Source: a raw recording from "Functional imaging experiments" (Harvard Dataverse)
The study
The authors image one type of mushroom body output neuron (MBON03, MBON04 or MBON22) by two-photon microscopy in 27 tethered adult Drosophila, single- or group-housed. Each fly has five 5-minute trials: alone (the control), before, during, and 1 h and 2 h after a second fly enters.

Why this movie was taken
It is trial 3 of 5 ("during", second fly just let into the arena) for one female, group-housed as inferred from the file label "gro", head-fixed on an air-supported ball. MBON22 (MBON-calyx) neurites express GCaMP6s and tdTomato. Three panels show one field: top, GCaMP6s (green, brighter when calcium rises); middle, GCaMP6s dF/F, black (0 or less) to pale yellow (1.5 or more), F0 being each pixel's 20th percentile in this movie; bottom, tdTomato (magenta, calcium-insensitive). Single plane, 0.386 µm/pixel, orientation unknown; 300 frames 1.00 s apart, each the mean of 8 raw frames, smoothed and rigidly aligned on tdTomato. Edges exposed by alignment are filled by reflection. Focal drift, deformation and bleaching are uncorrected, so changes shared with tdTomato may not be calcium. The authors excluded the first minute, when laser onset appeared to affect fluorescence. There is no timed stimulus; walking and encounters are not shown.

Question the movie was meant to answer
What does MBON22 calcium activity do, if anything, when another fly has just been let in, compared with the same fly's other trials?

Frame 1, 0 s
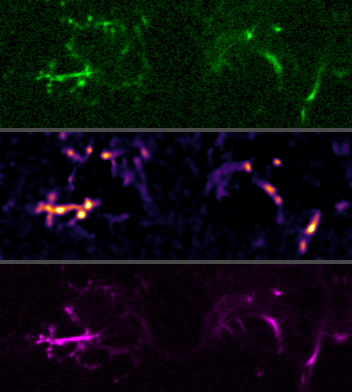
MBON22 is an atypical mushroom body output neuron. Anatomical work places its dendrites in the calyx, the adjoining pedunculus and the lateral horn, and its terminals in the crepine of both hemispheres (PMC4273437). In the main calyx projection neurons deliver mainly olfactory input to Kenyon cells (PMC7909955), so MBON22 can read calyx activity and pass it to other brain regions. Spiking and synaptic input let calcium into its neurites, where it brightens GCaMP6s; tdTomato tracks only how much neurite is in focus. The experiment asks whether a newly admitted fly, a source of smell, sight, touch and probably a change in walking, shifts this calcium level.

The plane cuts neurites in two clusters: a thick process with short, beaded side branches and a looping arbor of fine varicosities, and, across a gap, a fan of thin branches near two thicker cut segments. A faint tdTomato fibre appears to bridge them, as expected for arbors of one neuron. The two clusters could be its calyx and lateral-horn dendrites, but with the orientation unknown this is a guess.

MBON22 starts well above its own low reference, with dF/F strongest along the beaded process, in scattered varicosities and in the far oblique neurite, but weak in the fan. This may be elevated calcium, yet laser onset, less bleaching or a different focus could also produce it, so it cannot yet be called a social response.

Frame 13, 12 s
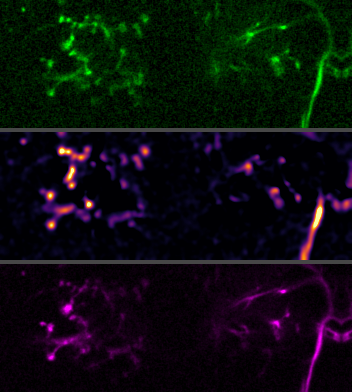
The brain moves relative to the imaging plane over this interval, so MBON22's apparent change in activity is mostly a change in which of its neurites are sampled. For about 8 s the arbor holds nearly steady, apart from a brief shift at 6 s that reverses. It then blurs at 10 s, and by 12 s a different slice is in view. The thick beaded process and bridging fibre fade, varicosities replace them, and a long, bending neurite with side branches fills in beyond the fan. tdTomato shows the same replacement, which calcium cannot cause. The fly probably moved, through walking, struggling or proboscis extension, but its behaviour is not shown.

The upper varicosities stay brighter in GCaMP6s than tdTomato would predict, as they were at the start. That could be local calcium or uneven reporter levels.

The strong starting dF/F now looks less like elevated calcium, because pixels that neurites enter and leave acquire a low F0. No response to the other fly can be read here.

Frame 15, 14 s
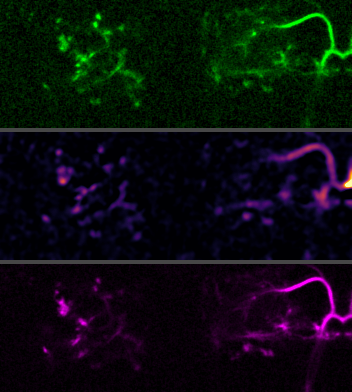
MBON22 is still being carried through the imaging plane, so this interval reveals more of its wiring than its activity. At 13 s the arched neurite, the long descending process and a lateral branch are in focus together, apparently meeting at a junction. By 14 s the descending process has nearly vanished beyond that junction, while the arch and lateral branch are sharp. tdTomato changes in step, so this is displacement rather than calcium falling in one branch and rising in another. These smooth, thick segments probably carry signals between MBON22's finer arbors, but their polarity is unresolved.

The arch is now among the brightest GCaMP6s structures but has only moderate dF/F, so its pixels probably contain neurite for much of the trial. The brain may be nearing its more usual position. In the varicose arbor, dF/F drops as different varicosities enter view. Some outer branches remain GCaMP6s-rich but tdTomato-poor, consistent with uneven reporter levels or local calcium. No social response can be separated from motion.

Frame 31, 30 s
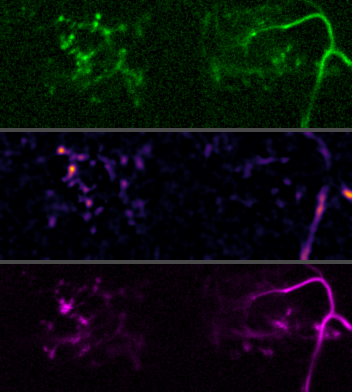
MBON22 now stays near one depth but moves in and out of it, so its branches reveal brain movement better than they reveal firing. The descending process is nearly absent at 14 and 17 s, returns by 19 s, fades at 22 s, partly returns at 25 s, weakens at 27 s and is continuous at 30 s. tdTomato follows the same sequence. The upper varicosities' dF/F rises at 19, 25 and 30 s, when that process is in focus, so these apparent flashes probably share the motion. Repeated body movement is a plausible cause, but behaviour is not shown.

The three-way junction is clear at 30 s, supporting its earlier identification. The lateral branch's earlier upturned end, with its extreme dF/F, was probably edge reflection.

The arch separates two kinds of dip. At 17 s its tdTomato dims by about a sixth along with GCaMP6s, so that dip is defocus. At 23 to 24 s tdTomato is unchanged while GCaMP6s relative to tdTomato is about 15% below its level at 14 to 15 s, so calcium probably did fall a little before recovering by 27 s. At 30 s both reporters weaken together, which is focus again. No sustained, neuron-wide calcium rise appears, and this still falls within the excluded first minute.

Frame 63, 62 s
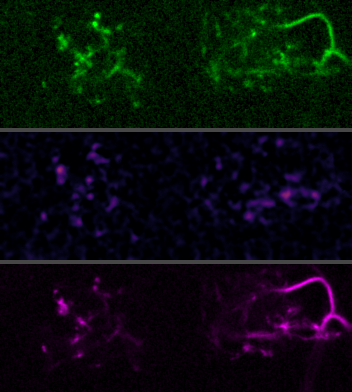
MBON22 shows its first clear calcium swing: a fall to a low at 42 to 45 s, then a climb to 57 s. At the low the arch is sharp in tdTomato, yet its GCaMP6s relative to tdTomato is about a quarter below its level at 57 s. From 46 s dF/F climbs along the arch, the junction and the lateral branch together. The comparison of 35 s with 57 s also holds, because the descending process is largely out of focus in both and the arch's tdTomato is alike, but dF/F is higher at 57 s. Firing or stronger synaptic input could raise calcium across connected branches like this. A faint lift outside the neurites also begins at 46 s, but it is only a few percent of the arch's brightness and cannot account for the climb.

By 62 s the arch's dF/F has collapsed, mostly because the plane has shifted: its tdTomato drops by about a fifth within a second, its inner end fades and fine branches near the junction sharpen in both reporters. GCaMP6s falls slightly more than tdTomato, so a small calcium decline may be included. The upper varicosities are bright at 42 to 46 s, when the descending process is in focus, so their peak again follows depth.

The swing falls within the excluded minute, with no encounter timing to link it to the other fly.

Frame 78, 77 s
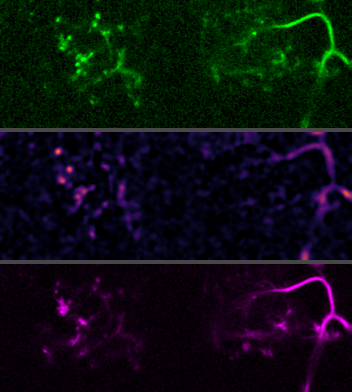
MBON22 now falls to another low and shows a second plausible calcium rise, as large as the one that peaked near 57 s and just past the excluded minute. At 68 s the arch is bright in tdTomato but its GCaMP6s has already weakened, and the low lasts until about 71 s. From 72 s dF/F climbs along the arch, through the junction and into the adjoining branches, and within about 4 s the arch regains roughly a third of its GCaMP6s relative to tdTomato. Several varicosities in the separate arbor brighten too. At 67 and 68 s the arch's tdTomato looked much as it does at 75 to 77 s, yet its dF/F was much lower, so refocusing cannot explain the rise. Firing or a burst of synaptic input could raise calcium across both regions.

The near-absence of dF/F at 70 s combines two causes: calcium is low, and the plane has also shifted, because tdTomato dims and the descending process fades. The bright lower end of the descending process clearly follows focus, and the lateral branch's tip lies at the unreliable edge.

The fan stays weak, so the rise is not visibly uniform. Whether the other fly, walking or spontaneous activity drives it remains unknown.

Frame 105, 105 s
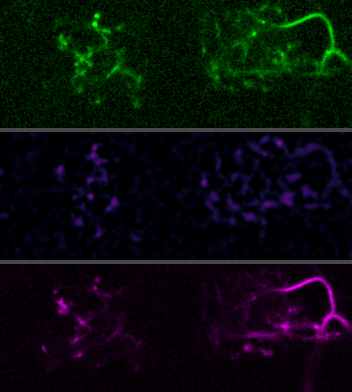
MBON22's second rise now looks like a real calcium fluctuation: the arch and junction stay elevated through about 87 s, subside to a low near 93 s, then recover fully by 99 to 102 s. The arch separates from the focus-sensitive descending process. At 86 s that process has faded while the arch's dF/F remains high; at 93 s the process is well in focus again while the arch has dimmed. The arch's tdTomato is nearly the same at 86, 93 and 101 s, but its GCaMP6s is about a fifth lower at 93 s. Changing synaptic drive or firing best explains these swings over several seconds. The tdTomato-rich varicosities of the separate arbor fall and recover with the arch, so the change is shared across the gap.

By 105 s the brain has shifted. The descending process fades strongly, the varicosities change, and fine branches of the fan sharpen in tdTomato as well as GCaMP6s. The fan's patchy dF/F is therefore mainly new neurite in view, not activity spreading into it. The arch's GCaMP6s falls almost in step with its tdTomato, so this drop is defocus and calcium is probably little changed. Nothing visible ties these swings to the other fly.

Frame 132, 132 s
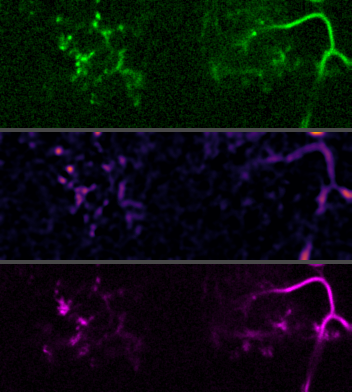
MBON22 is first carried out of its usual depth, then shows a third calcium rise as the brain settles back. At 109 and 114 s, the arch dims by more than half in both reporters while the fan's fine branches sharpen in both, so the fan's patches of high dF/F mark neurite entering the plane, not activity moving into it. GCaMP6s relative to tdTomato hardly changes in the arch, so calcium probably does not collapse while the brain is displaced. The shift lasts several seconds, suggesting a held change in brain position rather than a brief jerk.

At 119 s the arch's dF/F is near zero, but its tdTomato is still about a fifth short of its later level, so this is mainly incomplete refocusing with only slightly lowered calcium. By 121 s focus is restored, and the arch, junction and lateral branch then keep brightening to about 124 s and hold to 127 s while tdTomato is level. This second step, around 15%, fits renewed firing or synaptic input, and the tdTomato-rich varicosities of the separate arbor join it. Between 127 and 129 s the arch's dF/F falls though its tdTomato stays fairly bright, and it is still reduced at 132 s when focus matches 127 s. Falling synaptic drive or firing could explain that.

Different varicosities sharpen at 132 s, so their bright spots remain ambiguous. These swings recur without a visible link to the other fly.

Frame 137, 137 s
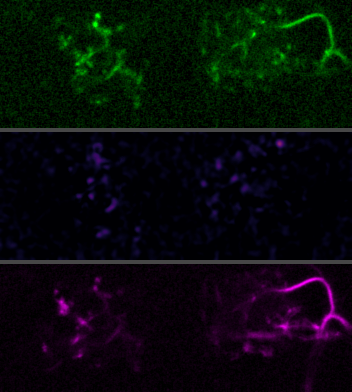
MBON22 continues the decline that began before 132 s, and its arch, junction and lateral branch reach the low end of their calcium range. Their dF/F is still moderate at 134 s, drops sharply at 135 s and is nearly absent by 137 s. The arch's tdTomato stays bright, so loss of focus alone is unlikely to explain the whole fall. Reduced firing or synaptic input, with calcium then being cleared from the neurite, is the likelier cause.

The brain also drifts, however. The descending process fades in both reporters while fine branches sharpen near the junction and in the fan, so the abruptness of the drop may partly reflect defocus. The fan's small dF/F spots at 137 s are again probably new neurite in view. Some cross-running branches near the junction are strong in tdTomato but barely visible in GCaMP6s, suggesting uneven reporter levels, low calcium or another tdTomato-bright structure.

The outer varicosities also lose dF/F while a neighbouring tdTomato cluster persists, which hints at a shared decline, though individual varicosities refocus.

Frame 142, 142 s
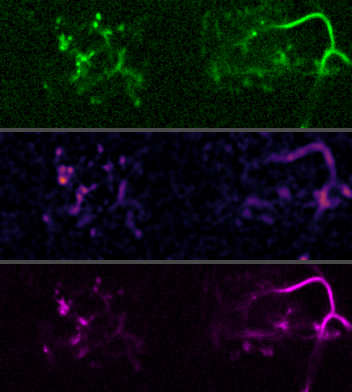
MBON22 first returns toward its usual depth, then shows a fourth probable calcium rise, and here the two steps separate in time. At 138 s the descending process snaps back into focus in both reporters and several varicosities sharpen, yet the arch's dF/F stays close to its low. Only between 140 and 142 s does dF/F climb along the arch and junction, while their tdTomato barely changes and the descending process is fading. Refocusing therefore explains the first step but poorly explains the second, which fits renewed firing or synaptic input.

The cross-running branches near the junction also gain dF/F although their tdTomato is no stronger than at 137 s, so their earlier dimness was probably at least partly low calcium. In the separate arbor, the tdTomato-rich varicosity cluster brightens in GCaMP6s too, suggesting a shared rise. A faint dF/F lift outside the neurites means out-of-focus signal may contribute. The social cause remains untested.

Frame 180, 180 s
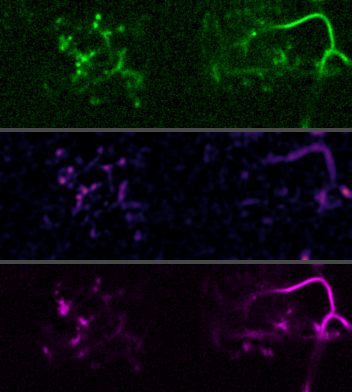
MBON22's fourth rise peaks near 147 s, and two further rises follow, near 155 to 164 s and 172 to 179 s. At 146 to 149 s GCaMP6s relative to tdTomato is the highest yet, in the arch, the cross-running branches near the junction and the tdTomato-rich varicosities of the separate arbor alike. From 150 to 154 s it subsides, with some defocus. A fifth rise begins at 155 s and brings the arch's dF/F back almost to its previous peak by 158 s, with the arch's tdTomato also back to its usual brightness.

At 161 s the descending process nearly disappears and fine branches sharpen in both reporters, so much of their patchy dF/F is new neurite in view. The arch nevertheless keeps its raised GCaMP6s for its tdTomato through 164 s, so calcium probably stays up across this shift. By 165 to 170 s the usual depth has largely returned and the arch is lower, a real though modest decline. Arch, junction and varicosities then brighten together from 172 s. A brief defocus near 177 s dims the arch in both reporters without lowering their ratio. The views at 174 and 180 s are almost identical in tdTomato, yet the arch is about a tenth dimmer in GCaMP6s at 180 s, so declining firing or synaptic input explains that fall better than focus.

These repeated, transient swings fit fluctuating drive better than one sustained response to the other fly, but spontaneous, walking-related and social causes remain inseparable.

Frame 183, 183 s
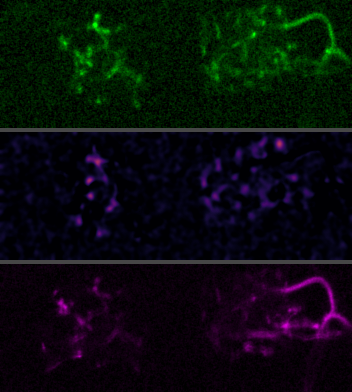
MBON22 leaves its usual depth in two steps while its calcium eases down from the last rise. The arch's dF/F falls steeply between 180 and 181 s and partly rebounds at 182 s, but its tdTomato drops by about a quarter at 181 s and recovers with it, so this dip and rebound are a brief displacement rather than calcium. GCaMP6s relative to tdTomato falls only gently, by about a tenth from 180 to 183 s, which fits slowly declining firing or synaptic input beneath the movement.

By 183 s the descending process has nearly vanished and the arch and junction are dimmer in both reporters, while fine branches of the fan sharpen. The fan's scattered dF/F spots, like those at 161 s, therefore mark mainly newly sampled neurite rather than activity spreading into it. Different varicosities also appear in the separate arbor. The recurring shift fits repeated body movement, but nothing links it to the other fly.

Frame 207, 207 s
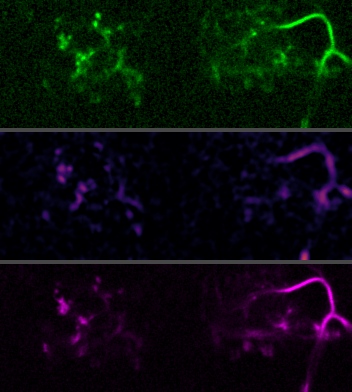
MBON22 first sits in a calcium low, then rises and stays up across a brain displacement. From 184 to 191 s GCaMP6s is about a fifth below its usual level for the amount of arch in focus; at 187 s the arch and descending process are sharp in tdTomato, but the arch's dF/F is only slightly raised. The cross-running branches and the tdTomato-rich varicosities are low too. At 192 to 193 s the arch brightens by roughly a quarter relative to tdTomato, and at 195 and 207 s, with tdTomato much as at 187 s, dF/F is clearly higher along the arch, junction and lateral branch. Refocusing explains this poorly, so stronger firing or synaptic input is likely.

The brain is displaced from about 196 to 204 s, when the arch dims in both reporters and its dF/F drops toward zero. Its GCaMP6s relative to tdTomato nevertheless stays close to the raised level, so one elevation of at least 15 s is more likely than two separate rises, although out-of-focus signal makes the displaced frames less certain.

The same fan spots return at 183 and 199 s, supporting recurrent movement to a similar position. They are somewhat brighter at 199 s although tdTomato looks much alike, so the fan's patches may also carry some of the shared calcium signal. Neither the movement nor the rise can be assigned to the other fly.

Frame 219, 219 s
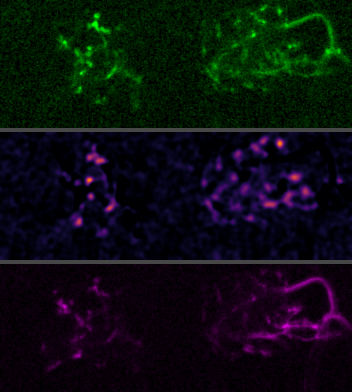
MBON22 holds its raised calcium as a plateau through this whole interval. From 207 to 215 s dF/F stays high along the arch, junction and lateral branch, with GCaMP6s relative to tdTomato level or slightly climbing. The descending process's lower end fades by 213 s and returns by 215 s, so small focal changes do not set the arch's level. The tdTomato-rich varicosities and the cross-running branches are raised too. Maintained firing or synaptic input probably balances calcium clearance here.

The apparent end is focus. At 217 s the arch's dF/F falls, but its tdTomato has also slipped and cross-running branches near the junction are sharpening, while GCaMP6s relative to tdTomato is as high as on the plateau. By 219 s the brain has moved again: arch and descending process dim in both reporters, while fan branches and different varicosities sharpen. Their dF/F spots are mainly newly sampled neurite, and the arch's near-zero dF/F is not silence, because what remains of it is still GCaMP6s-bright for its tdTomato. Nothing links the plateau or the movement to the other fly.

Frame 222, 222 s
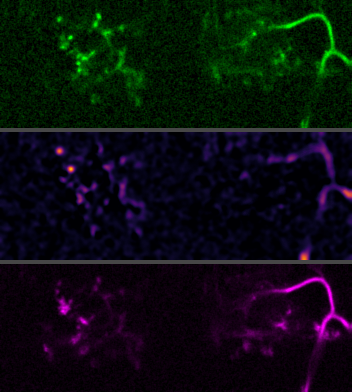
MBON22 is carried back to its usual depth, and its main branches come back into view with moderately raised calcium. The brain holds its displaced position through 220 s, with the same fan branches in focus. At 221 s the fan weakens while the descending process reappears faintly in both reporters, and by 222 s the arch, junction and descending process are sharp. A held posture followed by a quick release would fit this, but the fly's behaviour is not shown.

The arch's dF/F rises with its tdTomato, so the jump is refocusing. GCaMP6s relative to tdTomato in fact eases down by several percent, from its plateau value to a middle level well above the lows near 137 and 187 s. Calcium therefore seems to be carried over from the earlier plateau and slowly subsiding rather than newly raised. The two bright varicosities in the other arbor, and the ends of the branches at the field's edge, follow depth because they have just come into view.

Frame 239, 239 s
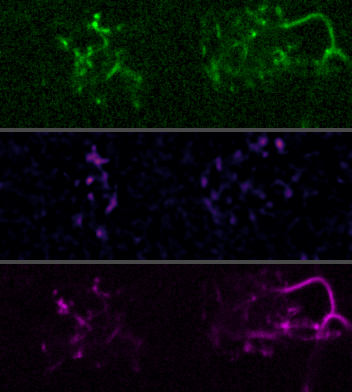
MBON22's main branches hold a middle calcium level, rise slightly, and then fall sharply just before the brain moves. From 222 to 229 s GCaMP6s relative to tdTomato is steady. Between 230 and 235 s it is higher by under a tenth in the arch, but tdTomato dims over the same seconds, which hides the rise in dF/F. Branches near the junction gain faint dF/F then too, although they also sharpen and the surroundings lift, so this small rise is tentative.

The fall is clearer. By 238 s the arch's GCaMP6s relative to tdTomato has dropped about a quarter from 233 s, although tdTomato in the two frames is nearly identical. The tdTomato-rich varicosities of the separate arbor decline with it. Falling firing or synaptic input across the neuron would explain this.

By 239 s the arch dims in both reporters and the descending process weakens while fan branches emerge, so the fan's dF/F spots again mainly mark newly sampled neurite. The arch's near-zero dF/F now has two causes, defocus and calcium that was already low before the shift. No social link is visible.

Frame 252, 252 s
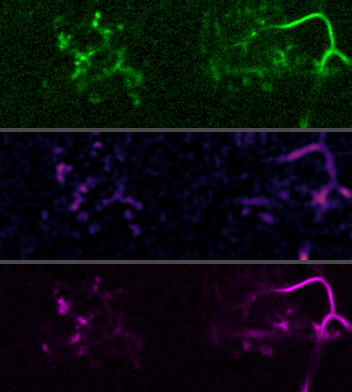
MBON22 stays in a calcium low for several seconds after the brain has returned, then rises strongly. The brain is back near its usual depth by 242 s, wobbles at 243 s and settles by 244 s, and the fan's dF/F spots fade as its branches leave focus. Throughout, the arch's tdTomato is bright at 242 and 244 s but its dF/F is almost absent, and this low persists to about 246 s. By 248 s dF/F has climbed along the arch, junction and lateral branch, and it holds through 252 s. Between 244 and 252 s the arch gains more than 40% in GCaMP6s at the same tdTomato brightness, so renewed firing or synaptic input is the likely cause and refocusing is not.

The cross-running branches give further support: their tdTomato is weaker at 252 s than at 239 s, yet their dF/F is higher. The tdTomato-rich varicosities of the separate arbor roughly double, so the rise is shared across both arbors.

The low outlasts the movement by a few seconds, so calcium does not simply rebound when the brain comes to rest. Behaviour and encounters are not shown.

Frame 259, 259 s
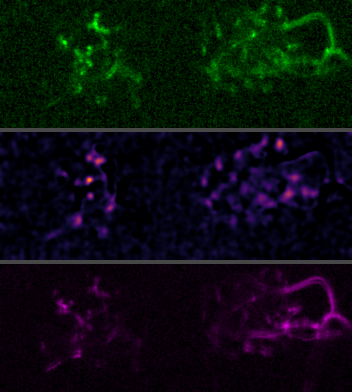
MBON22 holds its latest rise as a second plateau, and the brain moves before any end to it can be seen. From 252 to 257 s, dF/F stays raised along the arch, junction and lateral branch, apart from a small dip at 254 s. The descending process's end fades and returns meanwhile, so small focal changes again do not set the arch's level. Counting from 248 s, the elevation has lasted at least 10 s and fits maintained firing or synaptic input.

At 258 s the arch's dF/F drops, but its tdTomato has dimmed by about a fifth and branches near the junction are already sharpening. GCaMP6s relative to tdTomato is undiminished, as at the end of the plateau near 217 s, so the shift mimics a fall rather than calcium dropping at movement onset.

By 259 s the arch dims and looks doubled in tdTomato, probably from movement within the averaged second. Fan branches and a thin neurite beside the other arbor emerge in both reporters, so their dF/F mainly marks new neurite. No social link is visible.

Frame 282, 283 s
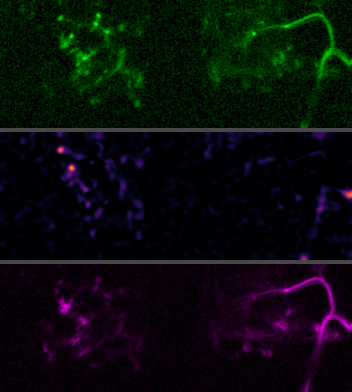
MBON22 probably keeps its calcium up through most of this interval, with a small peak near 268 to 270 s, and only falls near its end. The arch's dF/F is weak at 263 s and for much of the time afterwards, but its tdTomato is then a quarter to a third below its usual brightness, so the branch is partly out of focus. For the tdTomato in view, its GCaMP6s stays close to the earlier plateau. When focus improves around 270 to 271 s, dF/F reappears along the arch, junction and adjoining branches, and the cross-running branches and tdTomato-rich varicosities are bright for their tdTomato as well. Continued, slightly fluctuating firing or synaptic input fits this, though partial defocus makes the level less certain than in a steady view. The fan's spots return at 274 and 278 s as the brain moves toward its displaced position.

By 283 s the brain has moved differently: the descending process is continuous, the arch's thin inner extension sharpens and the fan fades, in both reporters. The arch's GCaMP6s relative to tdTomato has now slipped by about a tenth from 280 s, and the tdTomato-rich varicosities fall as well, suggesting a real decline beneath the defocus. The two bright varicosities are probably newly sampled, and the lateral branch's tip is edge-affected. No social cause is visible.

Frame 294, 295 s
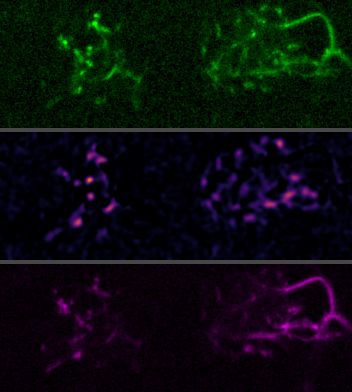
MBON22 passes through a calcium low and makes one more rise before the brain is displaced again. By 285 s the brain has left its unusual alignment, yet the arch's dF/F is almost absent through 287 s. Its tdTomato is a little below its usual brightness, which contributes, but GCaMP6s is also about a tenth low for that tdTomato, so calcium was probably down. From 288 s dF/F appears along the arch, junction and lateral branch together. tdTomato recovers somewhat in step, but between 287 and 292 s GCaMP6s gains about a fifth beyond what refocusing explains, and the tdTomato-rich varicosities and cross-running branches gain too, which fits renewed firing or synaptic input. A background lift slightly inflates the signal at 291 s, but at 293 s the background is dark again and the arch is still above its 285 s level.

By 295 s the arch dims in both reporters, the descending process nearly vanishes and fan branches sharpen, so the fan's dF/F spots are again mainly newly sampled neurite. What remains of the arch is still GCaMP6s-bright for its tdTomato, so the rise has probably not ended.

Near the trial's end, MBON22 shows recurrent, modest fluctuations rather than one sustained response. Whether the other fly alters them requires comparison with this fly's other trials, plus its walking and encounters.

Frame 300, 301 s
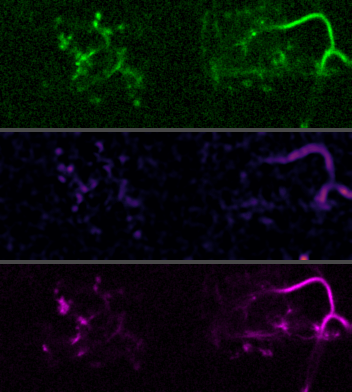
MBON22 stays displaced for about 4 s and is then carried back to its usual depth, ending the trial with moderately raised calcium in its main branches. From 295 to 299 s the same fan branches stay in focus, and their dF/F spots brighten slightly when the arch dims in tdTomato, so small depth changes explain that flicker better than activity does.

At 300 s the fan fades and the arch's tdTomato recovers to about three quarters of its level at 301 s, so its dF/F is still faint. By 301 s focus is restored and dF/F is clear along the arch, junction and lateral branch. The jump is refocusing, since GCaMP6s relative to tdTomato is unchanged between the two frames. That level is about a third above the low near 245 s, when the arch had similar tdTomato but almost no dF/F, and it resembles the rise seen just before the displacement. Calcium was therefore probably up throughout and simply came back into view. The descending process's bright lower end follows focus, and the separate arbor stays weak.

The trial ends without a sustained response attributable to the other fly.

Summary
MBON22 receives input in the calyx, pedunculus and lateral horn and sends its output to the crepine of both hemispheres (PMC4273437). Spiking and synaptic input raise neurite calcium, which GCaMP6s reports; tdTomato tracks how much neurite is in focus. During the first 14 s the brain moved to a new depth, so the strong starting dF/F cannot be read as activity. Afterwards, most change in the arch's raw GCaMP6s followed focus, but GCaMP6s relative to tdTomato swung independently of it by about 30% overall. The arch, junction and lateral branch swung together, and so did cross-running branches and the tdTomato-rich varicosities of the separate arbor, so the fluctuation is probably shared across much of the neuron. Lows came at 42–45, 68–71, 93, 135–140, 184–191, 238–246 and 283–287 s. Between them calcium was higher, peaking near 147 s and staying up for roughly 30 s at 192–221 and 248–281 s. Displacements, including 105–114, 183, 196–204, 219, 239–241, 259 and 295–299 s, exchanged neurites in both reporters and drove dF/F toward zero, often without a matching calcium fall. The trial ended with moderately raised calcium.

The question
With the other fly just let in, MBON22 shows recurrent, modest, probable calcium fluctuations and no sustained response. The best evidence comes from nearly identical views with different GCaMP6s, such as 68 versus 75 s, 93 versus 101 s, 174 versus 180 s, 233 versus 238 s and 244 versus 252 s. The same fly's other four trials show swings of similar relative size after the first minute: the arch's GCaMP6s-to-tdTomato ratio varies by about 10% (standard deviation over mean) when alone, before and during, 8% at 1 h and 11% at 2 h. An even deeper dip occurs before the other fly enters. The size of the fluctuations therefore gives no sign of a social response. Average calcium level cannot be compared here, because F0 and contrast are set within each movie and focal depth differs between trials. Walking and encounters are not shown, and one fly cannot establish a general effect.

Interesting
First, calcium does not consistently rebound after body movement. The arch often looks dim when the brain returns, but this is partly incomplete refocusing. Across 13 displacements after the first minute, the ratio changed little on average between return and several seconds later, with large scatter. The low at 238 s began before its displacement. Confidence is moderate that there is no fixed rule. Fast volumetric imaging with ball and body tracking would test it.

Second, the arch and the tdTomato-rich varicosities across the gap fluctuated together in all five trials, which suggests input or spiking that spreads through much of MBON22. Confidence is moderate for this movie and lower for the fan, which is often out of focus. Volumetric imaging with a voltage indicator, plus anatomical tracing, would test it.

Third, calcium stayed raised for about 30 s twice and dropped for only several seconds between, so brief withdrawals of drive may be as informative as rises. Confidence is moderate for the lows seen in steady views and low for their cause, which could be inhibition, arousal or walking. Recording MBON22 with its calyx inputs and behaviour, then silencing those inputs, would distinguish inherited from intrinsic changes.

